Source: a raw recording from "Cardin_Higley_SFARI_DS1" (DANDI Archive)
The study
MeCP2 regulates gene expression; its loss causes Rett syndrome and its excess causes MECP2 duplication syndrome. The authors used widefield calcium imaging of the neocortex in awake, head-fixed mice to compare control, MeCP2 knock-down and MeCP2 overexpression (CRISPR) animals.

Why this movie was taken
It is one of many recordings collected for that comparison, from the overexpression group; this excerpt was not chosen for its content. Dorsal neocortex, both hemispheres from above, possibly rotated or mirrored. GCaMP (470 nm excitation) brightens with pooled activity of many cells; the authors corrected for blood flow. Left: fluorescence, fixed contrast, gamma 0.7. Right: dF/F against each pixel's clip mean, smoothed, black -1.6% to white +2.2%. Midline and rear-vein changes are likely residual blood signal; mottling is noise. 200 frames, 0 to 59.7 s, about 0.3 s apart, each averaging 3 raw frames (10 Hz); every 4th image line used and interpolated. No motion or bleaching correction was added for this clip. Scale not recorded. No stimulus listed. Wheel speed (2 s means) is 2 cm/s at 16-20 s, otherwise 0; face movement (0-100 session scale) is 58 and 68 in those bins, otherwise 20-61.

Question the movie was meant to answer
Does cortical fluorescence change during this minute, where and when, and does any change relate to running or face movement?

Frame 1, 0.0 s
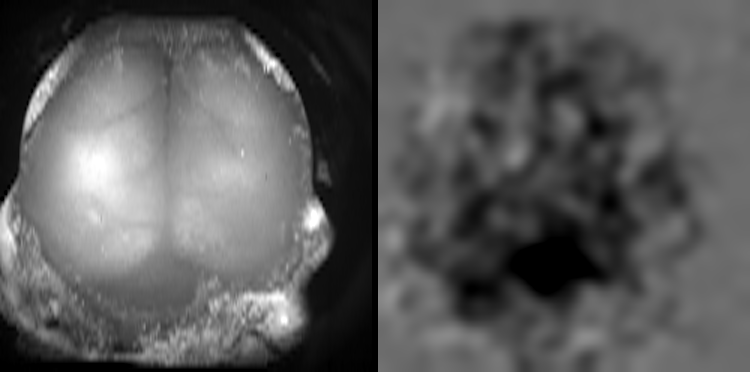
The dorsal neocortex of an awake mouse lies exposed to view through the skull, its two hemispheres meeting at the midline, where a large venous sinus drains blood backward. GCaMP brightens when calcium enters active neurons, so each patch pools spikes, synaptic input and neuropil from thousands of cells, smoothed by the indicator's slow decay. In other awake mice, arousal, whisking and running recruit cortex broadly through neuromodulators such as acetylcholine and noradrenaline, along with thalamic and motor-related input. MeCP2 tunes the expression of many neuronal genes, so its excess could alter this coupling between state and cortical activity; a single animal cannot show that, but this minute can show whether cortex changes around one brief run.

At the start, the mouse is not running, and the cortex sits slightly below its own clip average, with patchy dF/F and no coherent area or matched bilateral pattern standing out from noise. One hemisphere is brighter in raw fluorescence, which probably reflects uneven expression, optics or illumination rather than greater firing. The strongest deficit, at the rear midline beside the large veins, most likely reflects residual blood signal, so it should not be read as silenced neurons.

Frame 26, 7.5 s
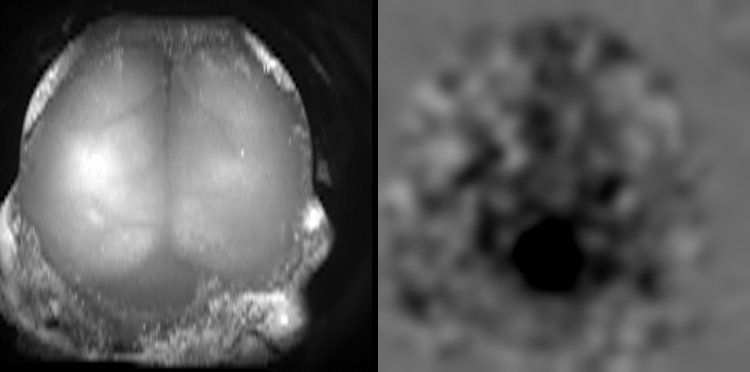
While the mouse stays off the run, blood in the large rear veins probably dominates the changing signal, and the cortex shows no sustained activation. The deficit at the rear midline spreads at 1.2 s through posterior and middle cortex on both sides and forward along the midline, eases by 2.4 s, and covers most of both hemispheres again at 3.3 s. It vanishes for a single 0.3 s sample at 3.6 s, when cortex also rises, and is back by 3.9 s, persisting to 7.5 s. More blood absorbs more excitation and emitted light, so swings in venous volume or oxygenation that escape correction could produce this; breathing or changes in venous pressure or vessel tone might drive them, but the sampling is too sparse to define a rhythm. The skull and cortical vessels hold their place, so a sideways brain shift is not the cause.

At 1.2 and 3.3 s cortex well away from the veins also sits about 0.8% below its clip average. A real dip in neuronal calcium cannot be excluded there, though its continuity with the vein favours blood. This gives a noisy pre-run baseline, with widespread dips already part of it, for judging the later bout.

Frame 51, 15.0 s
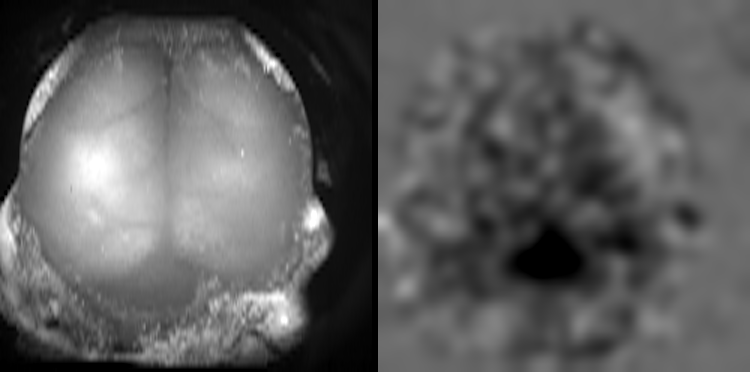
While the mouse is still off the run, the cortex passes through another widespread dip in calcium-dependent fluorescence, or in the light reaching the camera. The rear-vein deficit first lifts at 7.8 s, for one or two samples, and cortex rises with it to about its clip average. Both hemispheres then darken, to about 0.9% below average at 8.7-9.0 s, most strongly in medial and posterior areas and farther forward in one hemisphere, and by 9.9 s most of the cortex has recovered. A weaker dip at 12.6-13.2 s is strongest posteriorly and has shrunk by 13.8 s.

The dip at 8.7 s reaches well beyond the large veins, so local venous signal alone explains it less well, but it is only slightly deeper than the dips at 1.2 and 3.3 s. In other awake mice, quiet cortex fluctuates over seconds as many neurons briefly fall silent together; that could be happening here, with GCaMP's decay fast enough to follow. A brain-wide blood change remains equally possible, because the dip merges with the vein deficit.

By 15.0 s the cortex has returned to patchy noise, with no clear activation before the run.

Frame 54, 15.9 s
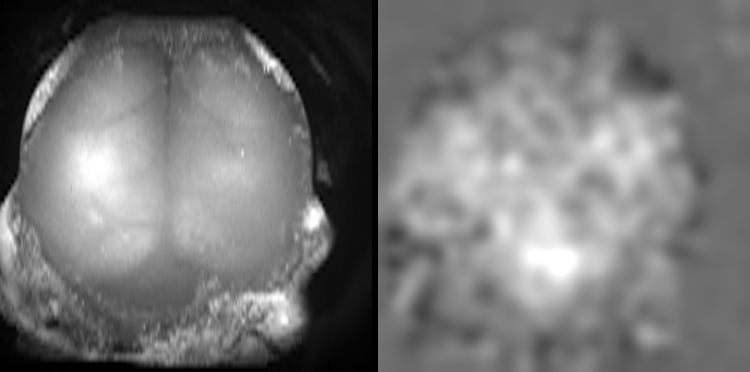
Both hemispheres brighten together at the threshold of the run, the first strong, widespread rise in this clip. Most of the cortex stays patchy through 15.6 s, then lifts to nearly 0.9% above its clip average within one 0.3 s step by 15.9 s, with bright patches in the middle and lateral cortex on both sides. GCaMP can rise that fast when many neurons fire together, and arousal and motor-related input around movement onset could drive such a bilateral rise. The 2 s behaviour averages cannot show whether cortex leads or follows the first step.

The rear-vein deficit shrinks from 15.0 to 15.6 s, then flips to the strongest brightening at 15.9 s, so part of the rise is probably not neuronal. Arterial dilation that follows neural activity usually takes a second or more and would darken the cortex, so it explains this poorly. A fast loss of venous blood is a better rival: in other mice, blood in the large draining veins falls early at run onset (PMC11931294), and even calcium-insensitive GFP in cortical neurons can brighten by about 1% then (PMC12119086). The skull and cortical vessels do not shift measurably. Whether the rise lasts into the run will help separate these.

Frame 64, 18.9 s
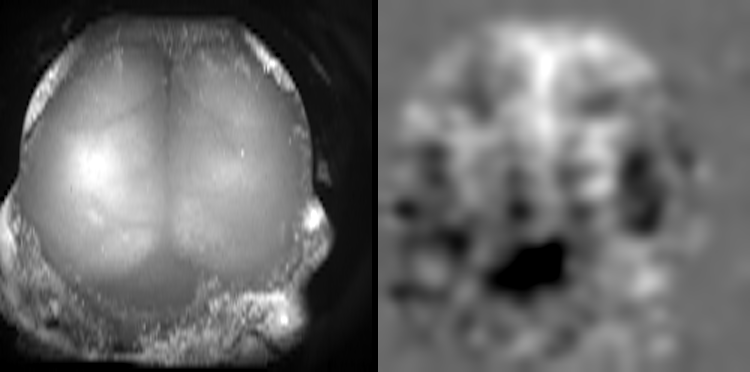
During the run, the cortex on both sides stays active for about 2 s, the longest rise so far, and then falls away unevenly. Middle cortex reaches its first peak at 16.2 s, eases without returning to baseline at 16.5 s, and stays high to 17.7 s, with strong paired patches in the two hemispheres and a matched rise in posterior cortex. Limb-sensory, motor and visual areas could contribute, driven by movement feedback and arousal. The rear-vein region darkens from 17.1 s while the cortex stays bright, so one shared blood or light change explains this plateau less well than the first step at 15.9 s.

By 18.0 s the cortical rise has halved, and it keeps fading with wheel speed still averaging 2 cm/s, so calcium does not simply follow running; it looks more like a response to starting. From 17.7 s the strongest signal is a frontal midline streak about 2% above average, much brighter than the frontal cortex beside it. That narrow shape follows the sagittal sinus, so blood probably dominates it, perhaps because draining veins hold less blood in early locomotion (PMC11931294); milder brightening beside it leaves room for secondary motor and cingulate firing. Lateral cortex dims on both sides as the vein deficit deepens at 18.9 s, consistent with delayed blood inflow or reduced firing.

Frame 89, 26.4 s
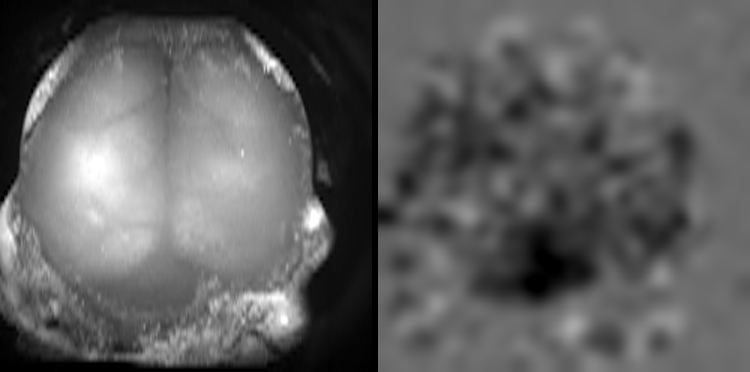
The cortex drops abruptly as the mouse stops, with no sustained activation outlasting the bout. At 20.1 s, just after the running bins end, medial and posterior cortex is still mildly bright, but between 20.4 and 20.7 s both hemispheres fall, to about 0.45% below their clip average by 21.0 s. Neurons falling quiet and GCaMP decaying would contribute, and a delayed inflow of blood that absorbs light could deepen the dip.

The frontal brightening persists as a narrow midline streak to 20.1 s, then fades only gradually, until about 22.8 s, well after the cortex has dropped, while the rear veins go from deep deficit to bright. That shape and slow fading fit the venous sinus better than frontal firing.

From 21.0 to 25.5 s, middle cortex of one hemisphere averages about 0.4% below its partner, the largest sustained side difference so far, probably near limb-sensory or motor areas. It sits near its pre-run level while the other side is higher. Local post-run suppression or lingering vessel dilation could cause this, and its one-sidedness argues against a global arousal drop. At 26.4 s the rear-vein deficit returns with weaker dimming across both hemispheres, resembling the pre-run dips, so those fluctuations do not require running.

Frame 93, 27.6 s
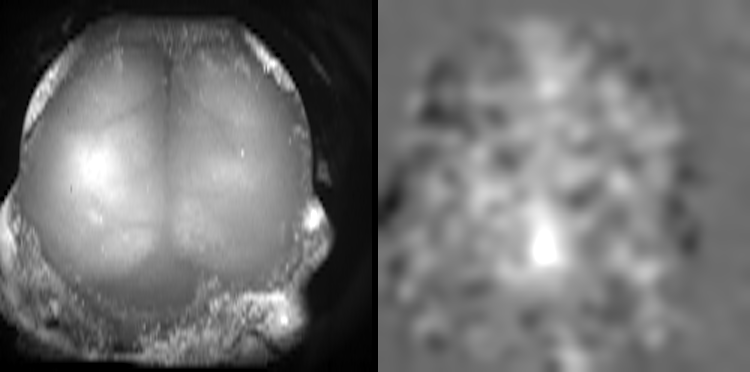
Without any running, the cortex swings from a dip to a mild, widespread brightening that starts like the one at 15.9 s but is about half as large. The rear-vein deficit shrinks from 26.4 to 27.3 s, then flips within one 0.3 s step to the strongest brightening at 27.6 s, while both hemispheres and the frontal midline lift. Because the peak follows the venous sinus, a sudden change in venous blood probably contributes; the skull and cortical vessels hold still, so brain displacement does not explain it. A brief burst of shared neuronal activity could add the cortical part, and an unrecorded facial twitch could accompany either. A single abrupt step of vein and cortex together is therefore not specific to run onset, although its size at 15.9 s still stands out.

Middle cortex behaves differently before this. It darkens on both sides at 26.7 s, then the dimming narrows by 27.0 s to a focus in one hemisphere that weakens by 27.3 s. Being separate from the vein, it could reflect a local pause in firing, though vessel dilation or noise could also do this.

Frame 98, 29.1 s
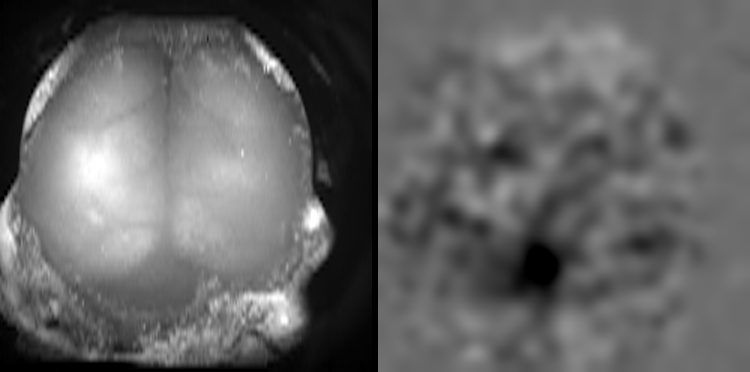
Middle cortex probably fires in a brief, matched burst on both sides while the mouse is not running. It is already bright at 27.6 s along with the rear veins, and at 27.9 s paired patches stand out at about 0.9% in the two hemispheres just as the veins turn dark, so a single shared blood or light change explains the second sample poorly. By 28.2 s only weaker paired patches remain against a darker cortex, and by 28.5 s they have sunk into the mottling, a decay that GCaMP could follow. Limb-sensory and motor neurons could be responding to a small postural or facial movement, or to spontaneous bilateral input, but the 2 s behaviour averages cannot show which. The paired pattern resembles the one at 17.4 s at half the strength and without its 2 s plateau.

A patch in one hemisphere brightens at 28.8 s and has largely faded by 29.1 s, too brief and one-sided to interpret. The rear veins swing from dark at 28.2 s to slightly bright at 28.5 s and deeply dark at 29.1 s, too fast for slow changes in vessel tone. Heartbeats would largely average out within each 0.3 s sample, and the tissue does not shift, so breathing or a brief venous pressure change is more plausible.

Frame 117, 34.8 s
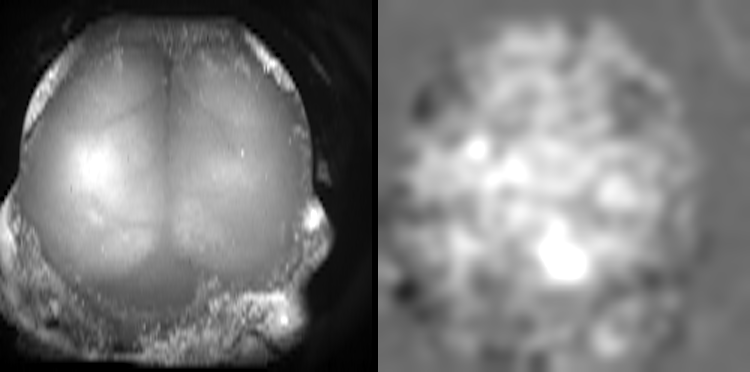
Both hemispheres brighten together by 34.8 s with the mouse not running, so the size of a broad cortical rise in this clip does not depend on locomotion. Shorter rises come first. At 32.1 s, and again more weakly at 33.0 s, middle cortex on both sides lifts as the rear veins flip from dark to bright, and each time the broad rise is gone 0.3 s later. These look like repeated single-sample events shared by vein and cortex, so venous blood probably contributes to them. At 33.9 s frontal medial and middle cortex are slightly bright while the rear midline is near its average, so that rise is not simply venous signal spreading forward.

A larger rise builds from 34.5 s, and at 34.8 s it covers most of the cortex, averaging 1.1%, as much as during the run, with strong middle-cortex signal on both sides. Limb-sensory and motor neurons are probably firing more, perhaps with a spontaneous arousal shift or a small body movement too brief for the 2 s records. The strongest signal is still at the rear midline, so a drop in blood absorption probably adds to it. Whether the cortex stays bright when the vein next reverses would help separate these.

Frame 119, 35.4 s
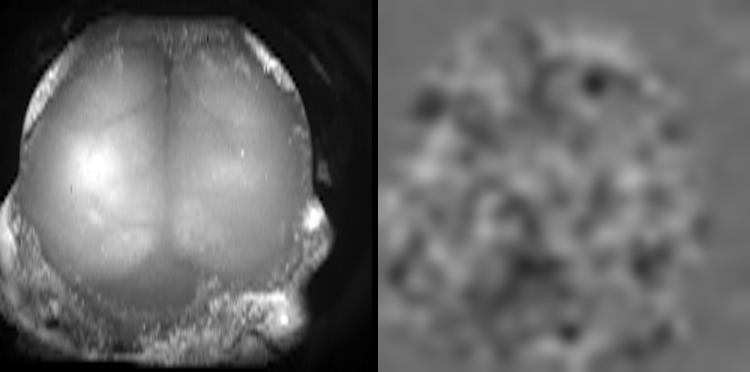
The shared rise ends quickly, and part of it outlasts the venous signal, which supports a neuronal contribution. By 35.1 s the rear midline has lost most of its peak, yet the cortex on both sides keeps about 70% of its rise, most clearly in middle and medial areas. By 35.4 s that brightness has broken into mottling, with medial posterior cortex dim. From first lift to loss the event lasts about 1 s, shorter than the 2 s plateau during the run. A brief volley of shared firing followed by GCaMP decay could produce this sequence, as could blood changes that reach the large veins and the cortex at different times.

The evidence is modest: the remaining brightness lasts one sample and crosses the midline, where residual blood signal may contribute. The sharpest middle-cortex spots at 34.8 s are gone within 0.3 s, so noise probably sharpened them, although middle cortex as a whole stays about 1% above average on both sides. With no running, the broad rise probably reflects a brief event rather than a sustained shift in arousal.

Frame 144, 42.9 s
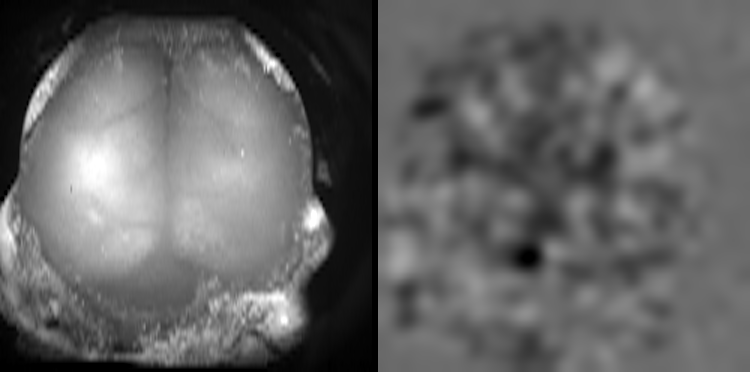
The cortex alternates between dips and brief shared rises while the mouse is not running, rather than settling into one quiet spell. Both hemispheres are dim at 35.7-36.0 s, 37.8 s, 39.3 s and 41.1 s, and between these dips cortex lifts within one step at 36.9, 38.1 and 39.9 s, by about 0.6% above average, with middle and posterior cortex rising on both sides. Each rise is sharp and fades over the next 0.3-0.9 s, and the rear veins are bright each time. Brief volleys of shared firing followed by GCaMP decay have this shape, but the vein's company means blood probably contributes.

The dips separate partly from the rear veins. At 37.8 s a frontal midline streak darkens along the sinus, where blood probably contributes. At 39.0-39.3 s, however, frontal and middle medial cortex are dim while the rear midline is bright, so the rear-vein signal alone cannot explain that dip. Motor and limb-sensory neurons may be firing less between volleys, though blood changes that differ between regions remain possible.

At 41.7 s posterior and middle cortex brighten mildly while the frontal midline stays dim, but the peak sits on the rear midline. By 42.9 s that peak has become a dark focus and the posterior rise is gone, which favours venous signal over sustained visual or retrosplenial activity.

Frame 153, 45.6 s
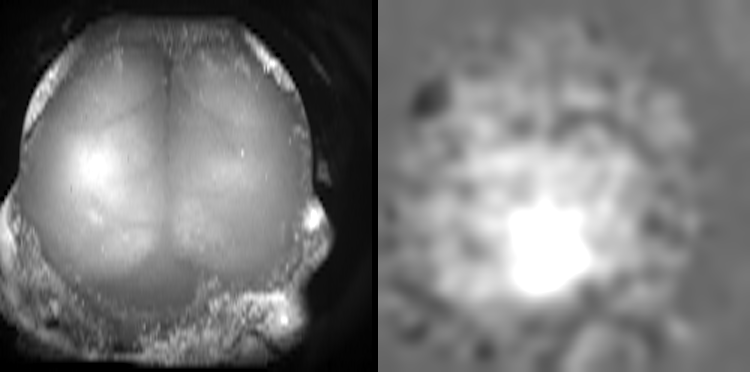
Both hemispheres brighten together twice while the mouse is not running, and the second rise carries the strongest rear-vein signal so far, though not the strongest cortical one. By 43.8 s, middle and posterior cortex lift on both sides while frontal cortex stays near or below its average. The strongest middle-cortex patch, in one hemisphere, lies apart from the rear-vein peak, so limb-sensory or motor neurons may have fired in a brief volley. By 44.4 s this has mostly faded, and cortex stays mottled through 45.0 s.

Within one 0.3 s step at 45.6 s most of the cortex brightens, reaching frontal areas weakly. It averages about 0.8% above its mean, less than at 17.4 or 34.8 s, while the rear veins jump to more than 4% and the signal spreads into adjoining medial cortex, probably including retrosplenial areas. Shared firing could drive the wider rise, but its centre on the venous sinus suggests that less blood absorption dominates. Adjacent bright and dark spots at the vein from 44.4 to 45.0 s could be neighbouring vessels changing differently, since the skull and cortical vessels hold their place. Whether cortex outlasts the vein will be informative.

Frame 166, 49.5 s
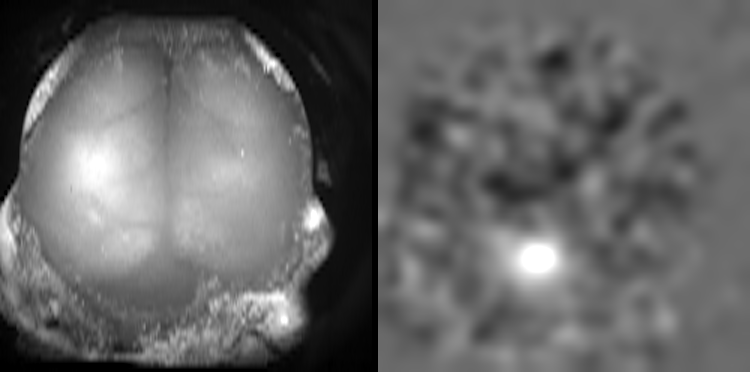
The cortex rises broadly twice more and then falls quiet before the rear veins do, so blood probably dominates the longest part of this brightening. At 46.2 s cortex averages 1.0% above its mean, with middle cortex up on both sides and a compact spot standing out in one hemisphere, apart from the vein. Limb-sensory or motor neurons could have fired in a brief volley; by 46.5 s most of the rise is gone, and by 46.8 s only posterior cortex stays mildly bright.

The rear midline then climbs from 47.1 s to more than 6% by 48.6 s, its largest value so far. Both hemispheres brighten with it, reaching about 1% and nearly the whole cortex at 48.0 s, and staying raised to 48.6 s with a streak along the midline toward the front. This is the longest broad rise outside the run, at about 1.2 s. Its shape follows the sinus and it is strongest in posterior cortex beside the vein, although frontal and middle cortex take part and their neurons may contribute.

By 49.5 s the vein remains a bright focus while medial middle cortex has dimmed. With no running, a lasting drop in venous blood absorption fits this better than prolonged cortical arousal.

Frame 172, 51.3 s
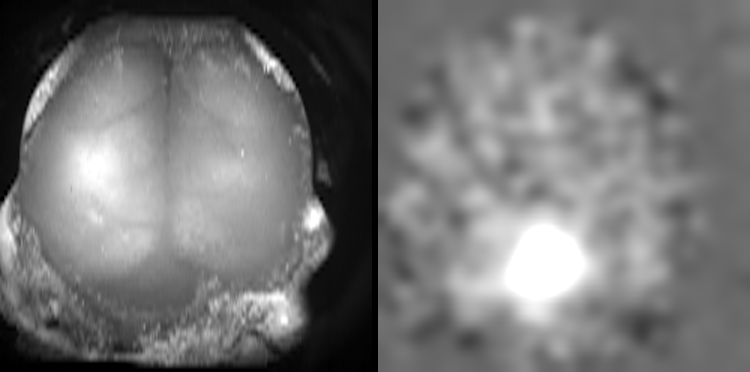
Blood in the rear veins probably drives another slow swing here, while the cortex on both sides lifts only mildly without running. The vein focus shrinks at 49.8 s, when frontal and middle cortex are dim, then expands from 50.1 s to a broad peak near 5% at 51.3 s, somewhat below its extent around 48 s. This build-up over more than a second, like the one before it, contrasts with the earlier single-step flips and fits falling venous volume or rising oxygenation better than a twitch or one breath. Slow vascular change therefore deserves weight beside the fast swings seen at 29.1 s.

Frontal and medial cortex brighten on both sides by 50.4 s, and a weak, diffuse rise of about 0.5% persists through 51.3 s. Shared low-level firing, perhaps with mild arousal, could sustain GCaMP this way, but the rise parallels the vein and lacks a distinct area separate from it. Posterior cortex brightens most beside the vein, mainly in one hemisphere, which favours spread of the blood signal over a retrosplenial or visual response.

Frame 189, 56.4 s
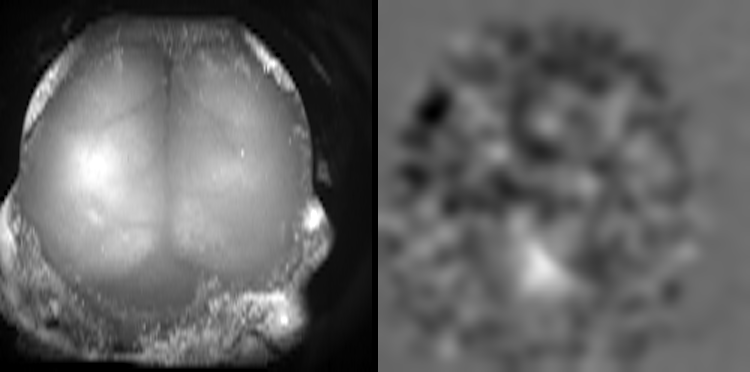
The cortex makes one more sharp, broad rise without running, and then the raised rear-vein signal finally weakens. The vein focus shrinks by 52.2 s as both hemispheres dim, then within one step at 52.5 s the vein jumps to its earlier maximum and cortex to 1.0%, with paired middle-cortex patches near 1.6% on both sides. By 52.8 s most of this is gone, leaving mild posterior and middle brightening at 53.1 s. The paired patches lie apart from the vein and match the sites active during the run, so limb-sensory and motor neurons may have fired together; the simultaneous vein jump means blood probably adds to it.

From 53.1 to 55.5 s the vein focus stretches sideways along the rear edge of one hemisphere. In mice, a transverse sinus leaves the midline sinus there, so the shape fits draining veins better than retrosplenial or visual activity. The slow swing at 51.3 s was probably a faster fluctuation riding on a longer venous rise.

Weak frontal medial brightening at 54.0 s fades into mottling, and a slight lift of posterior and middle cortex at 55.8 s is brief. By 56.4 s only a small vein focus remains, while frontal cortex and one hemisphere's middle cortex are dim, perhaps from reduced firing.

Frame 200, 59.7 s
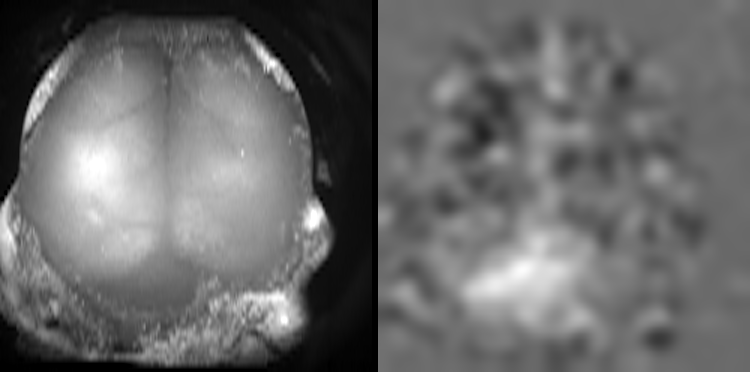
Middle cortex probably fires one more brief, roughly matched volley on both sides, without running. The rear-vein signal plunges at 57.9 s, when middle cortex of one hemisphere is already bright; by 58.2 s paired patches stand out on both sides, and they largely fade by 58.5 s while the vein stays dark. This repeats the opposition at 17.4 and 27.9 s, so limb-sensory and motor neurons may contribute, but blood correction that errs differently over vein and cortex could also produce it, and more often in this clip vein and cortex brighten together. A compact spot in one hemisphere holds its place through most samples, favouring fixed optics or a vessel over a volley.

At 58.8 s the vein flips back to bright and both hemispheres lift, staying mildly raised at 59.1 s. By 59.7 s the cortex is mottled, while signal remains along the probable transverse sinus, favouring blood.

Over this minute, cortex does change. The run carries the longest broad rise, about 2 s; rises as large but shorter, at most about 1.2 s, occur without running. One bout and 2 s face averages cannot establish coupling or a MeCP2 effect.

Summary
In the awake mouse, neocortical neurons admit calcium when they fire, and GCaMP pools this over thousands of cells. Blood in the overlying veins absorbs the same light, so each signal mixes neural and vascular physiology. Before the run, the cortex stayed patchy, with broad dips at 1.2, 3.3 and 8.7 s. Both hemispheres lifted abruptly at 15.9 s, around run onset, and stayed raised for about 2 s, with paired middle-cortex patches, while the rear veins darkened from 17.1 s. A frontal midline streak followed, lasted past the run and faded by about 22.8 s; it was probably mostly sinus blood. Cortex dropped below its average at 20.7-21.0 s. Without running, brief rises shared by vein and cortex recurred, including 32.1, 34.8, 36.9, 38.1, 39.9, 45.6-46.2, 48.0 and 52.5 s, with dips between them. Paired middle-cortex patches opposed the vein at 27.9 and 58.2 s. From 45.6 to 57.6 s the rear-vein signal was mostly raised, later extending along a probable transverse sinus. Brief shared firing probably contributes to the cortical rises, whereas blood probably dominates the largest signals. The skull and cortical vessels did not shift measurably, so sideways movement explains little.

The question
The movie answers this largely for when and where, and partly for behaviour. Cortical fluorescence does change, most strongly in middle cortex on both sides. The only run and the two highest face-movement averages coincide with the longest broad rise, 15.9-18.0 s, averaging up to 1.15%. It faded while the wheel still turned, so it looks more like a response to starting than to speed. Rises nearly as large occurred at rest (1.1% at 34.8 s, 1.0% at 46.2, 48.0 and 52.5 s), but lasted 0.3-1.2 s, so locomotion is not required for size. Outside the run, 2 s averages of cortex and face movement rose together modestly (rank correlation 0.53, 0.41 after removing the slow trend); the veins tended the same way, so this need not be neuronal. One bout and 2 s averages cannot give timing or separate running from face movement. One animal cannot test an effect of MeCP2 excess.

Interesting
First, the run pattern may be repeatable. In another session of this same mouse, a 2 cm/s run also brought a paired middle-cortex rise of about 1.8 s, followed by cortical dimming while the midline sinus brightened. Firing at movement onset followed by blood inflow would explain both. Confidence is moderate from two bouts; averaging many aligned bouts, with the sinus masked and a calcium-insensitive channel shown, would test it.

Second, at rest vein and cortex jumped together in single 0.3 s steps, sharing about half their fast variance, and cortex then faded over up to about 1 s. Breathing or venous pressure could drive both, or brief shared firing could coincide with micro-movements. The opposite signs at 17.4, 27.9 and 58.2 s show that one shared signal is not enough, though uneven blood correction could mimic this. Confidence in the pattern is good, in the cause low; 10 Hz traces with breathing, face video and electrodes in both hemispheres would test it.

Third, the rear-vein signal climbed from about 3% below its mean before the run to about 3% above it at 45.6-57.6 s, with faster swings on top. Slow changes in venous volume or oxygenation could follow vessel tone or arousal, although drift is possible. I am fairly confident in the trend, less so in its cause; reflectance imaging with pupil and breathing records would help.

